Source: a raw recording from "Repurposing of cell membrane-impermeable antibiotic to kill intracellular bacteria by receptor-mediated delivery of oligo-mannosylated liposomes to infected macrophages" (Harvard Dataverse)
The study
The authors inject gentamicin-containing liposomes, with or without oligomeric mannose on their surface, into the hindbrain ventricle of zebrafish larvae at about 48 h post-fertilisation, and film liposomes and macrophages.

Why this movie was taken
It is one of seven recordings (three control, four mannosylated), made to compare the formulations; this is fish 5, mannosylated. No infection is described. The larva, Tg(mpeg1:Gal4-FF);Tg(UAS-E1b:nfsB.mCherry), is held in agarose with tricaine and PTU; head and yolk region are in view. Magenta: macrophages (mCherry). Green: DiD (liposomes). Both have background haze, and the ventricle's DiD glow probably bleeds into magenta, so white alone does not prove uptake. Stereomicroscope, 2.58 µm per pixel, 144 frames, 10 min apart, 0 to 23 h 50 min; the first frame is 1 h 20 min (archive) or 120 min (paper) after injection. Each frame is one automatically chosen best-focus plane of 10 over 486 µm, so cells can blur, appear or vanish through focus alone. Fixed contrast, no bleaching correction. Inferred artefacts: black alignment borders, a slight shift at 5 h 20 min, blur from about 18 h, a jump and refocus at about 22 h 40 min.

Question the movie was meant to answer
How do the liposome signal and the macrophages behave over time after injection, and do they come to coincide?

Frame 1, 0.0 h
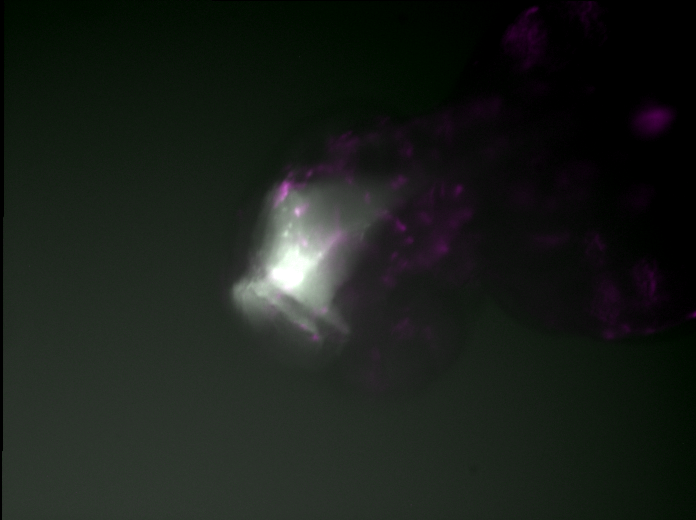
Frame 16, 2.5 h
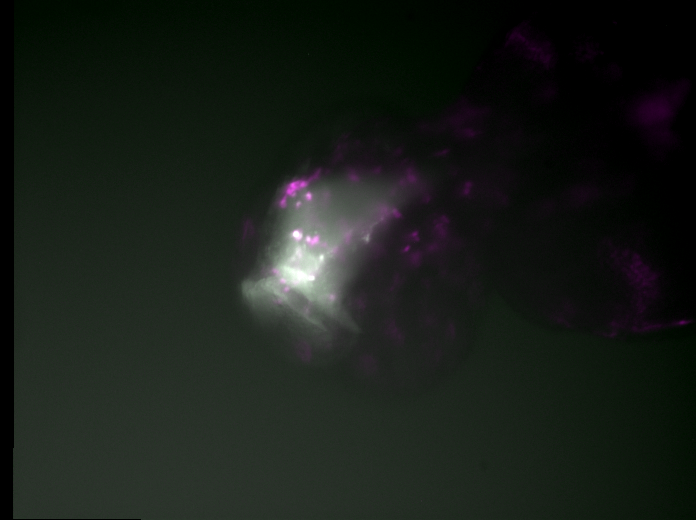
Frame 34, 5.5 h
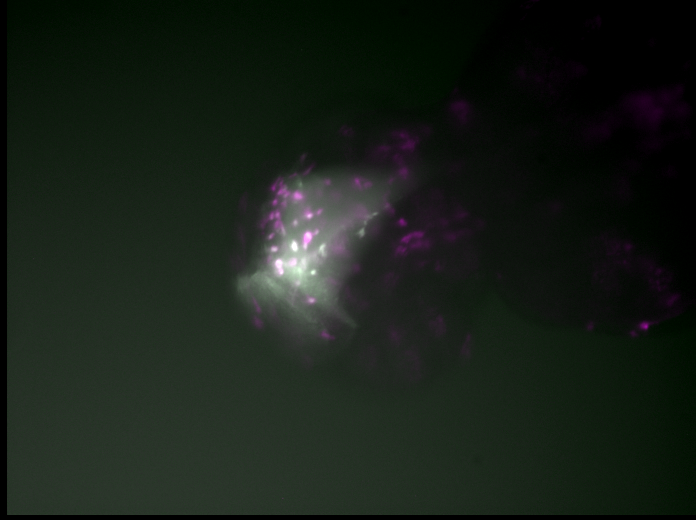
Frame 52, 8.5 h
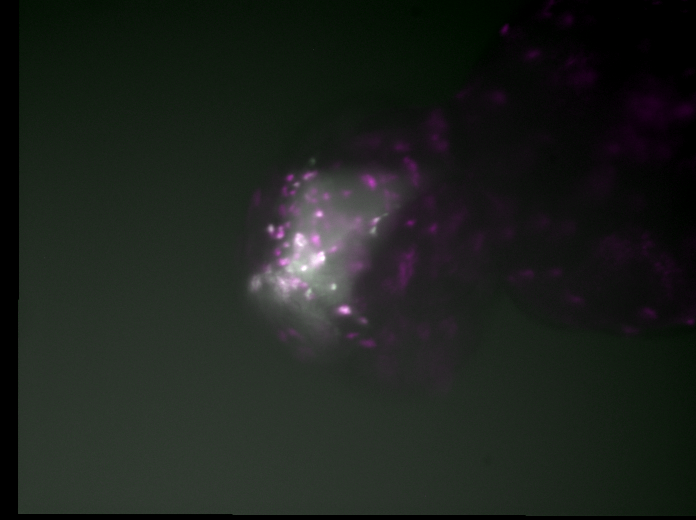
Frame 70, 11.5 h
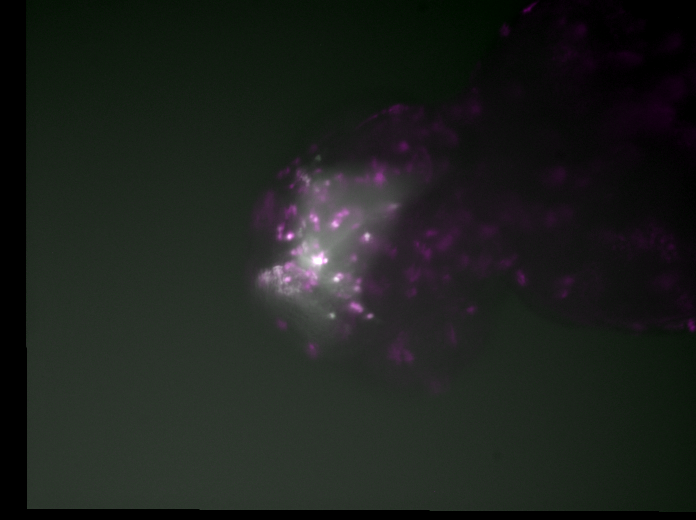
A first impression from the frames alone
A lodged DiD deposit seems to be collected by a macrophage hours after one is first seen against it. Seen: from about 1.7 h an mCherry-low DiD spot, later a pair, barely moves. An mCherry-positive cell lies against it from about 8.0 h. At 9.2 h one rounder, brighter body containing mCherry replaces the pair, and from about 10 h it moves toward the pool. Inference: this is the closest the movie comes to a before, during and after record of one uptake event, and the long wait suggests that contact or detachment limits clearance. Overlap in depth could mimic the merger.

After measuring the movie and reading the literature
A macrophage appears to collect a stuck liposome deposit
In one fish, one spot of dye-labelled liposomes sat on the wall of a brain cavity for about seven hours until a macrophage moved along the wall to it, the two became one body between two frames, and the body moved off leaving the site empty; whether the macrophage swallowed it could not be tested.

The tests that would decide this, following the site through all ten planes and using a membrane or phagosome marker, could not be run. What follows is one event in one fish, in single best-focus planes.

After liposomes are injected into the hindbrain ventricle, some DiD collects as dots on the wall. One dot, on the margin towards the nearer eye, can be followed from 1.7 to 9.0 h. It hardly moves, and its magenta is bleed-through: magenta/green stays near 0.83, as in other early DiD spots. No mCherry excess comes within 15 um in 38 of 38 frames up to 7.8 h. mCherry itself hardly enters green (0-3%).

At about 8 h an mCherry-bearing rod appears on the wall some 37 um away and closes at about 0.3 um/min. This corrects the first reader: it approaches for about an hour rather than lying against the spot. It already carries DiD. At 9.2 h the two become one rounder body. Green at the spot doubles and the ratio steps to about 1.3, while green in a region holding both changes by only about 10%: two loads added. From about 10 h the body moves down the wall, and the old site reads near zero in all 14 frames sampled from 11.2 to 17.7 h.

That is what is seen. Engulfment is inferred. Overlap in depth would produce the same sum but should leave the deposit behind. Several measurements count against a clean story: a second macrophage joins at 9.3-10 h; the body's green then falls to no more than the deposit alone and only partly recovers, so cargo may have been shared, lost or defocused; and another faint stretch of wall fades without the cell, so the apparent sweeping of a chain of dots on the way is not claimed. A DiD-loaded cell lacking mCherry could also have been eaten or joined.

The wider inference, that contact or detachment limits clearance, is untested. In this event most of the wait passed without a macrophage at the spot, which fits late encounter better than slow detachment. Other fish do not extend it: 0 of 5 shows the full sequence; fish 4 shows mCherry arriving at a static DiD spot, but slowly and in place; a control-fish deposit persisted beside passing macrophages. An automatic count of 36 of 92 tracks gaining mCherry has no chance baseline.

The record does not mention the event; the paper could not be opened. Phagocytosis of single particles by the same reporter cells in the same ventricle is published for Toxoplasma (PMC7390642). What remains new is a long-lodged liposome deposit with an apparent collection, once.

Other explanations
1. Overlap in depth with the deposit left in place (about 8%). For: summed signals are exactly what overlap gives; planes are about 54 um apart. Against: the old site reads 0-2 in f68-107, while the deposit was seen across both focal appearances in f11-55.
2. Independent detachment, dispersal or defocus just as a cell passed (about 12%). For: halved green after f61, fading of another stretch of wall. Against: loss from the site coincides with the only arrival in 45 frames, and the ratio stays mixed.
3. The 'deposit' is a DiD-loaded cell without mCherry (silenced Gal4/UAS macrophage, neutrophil, wall cell) that is eaten, joined, or starts to move (about 15%; overlaps with collection). For: patchy Gal4/UAS expression is established knowledge; no marker excludes it. Against: sessile for about 7 h, apparent shape changes follow focus.
4. Bleed-through, bleaching, contrast or splice artefact (under 2%): background and sharpness are flat across f54-58, ratio step is one frame.

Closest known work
Nearest: PMC7390642 (opened, passages read). Same: mpeg1 Gal4/UAS mCherry macrophages, hindbrain ventricle, frames before and after uptake of single green particles, macrophages moving with cargo. Differs: Toxoplasma, uptake at about 2-3 h, confocal stacks every 8 min, no hours-long wall deposit. Left as new: only that a liposome deposit can sit on the ventricle wall for about 7 h before an apparent collection (n = 1).
PMC4553390 (opened, passages read): zebrafish spinal microglia approach an ablated neuron, engulf it in 27 min on average and carry material away. Differs: dying neuron.
PMC7371701 (opened, passages read): liposomes in zebrafish blood-resident macrophages by colocalisation. Differs: intravenous; no single wall-deposit event in the passages read.
Not opened, abstracts only: PMC11385641 (protocells engulfed by zebrafish macrophages), PMC13142350 (killifish brain macrophages engulf extracellular material).

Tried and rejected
White colour as mCherry: rejected, ratio matches DiD bleed-through. mCherry leaking into green: 0-3%. Earlier contacts at f16 and f25: cells nearby, no excess on the spot. Gain of DiD at merger: none, the signal sums. Serial sweeping of the chain then the deposit: suggestive in the wall kymograph but dropped as a claim, because the chain dims by focus before any cell arrives and another stretch of wall fades too. End-of-track mCherry enrichment in all six fish: discarded, biased by its own ratio gate. The later search has no chance baseline. Montages of other sites in fish 4, 6, 2 and 3 were too hazy or crowded to add clean events. Mannose versus control: not compared, too few clean events.

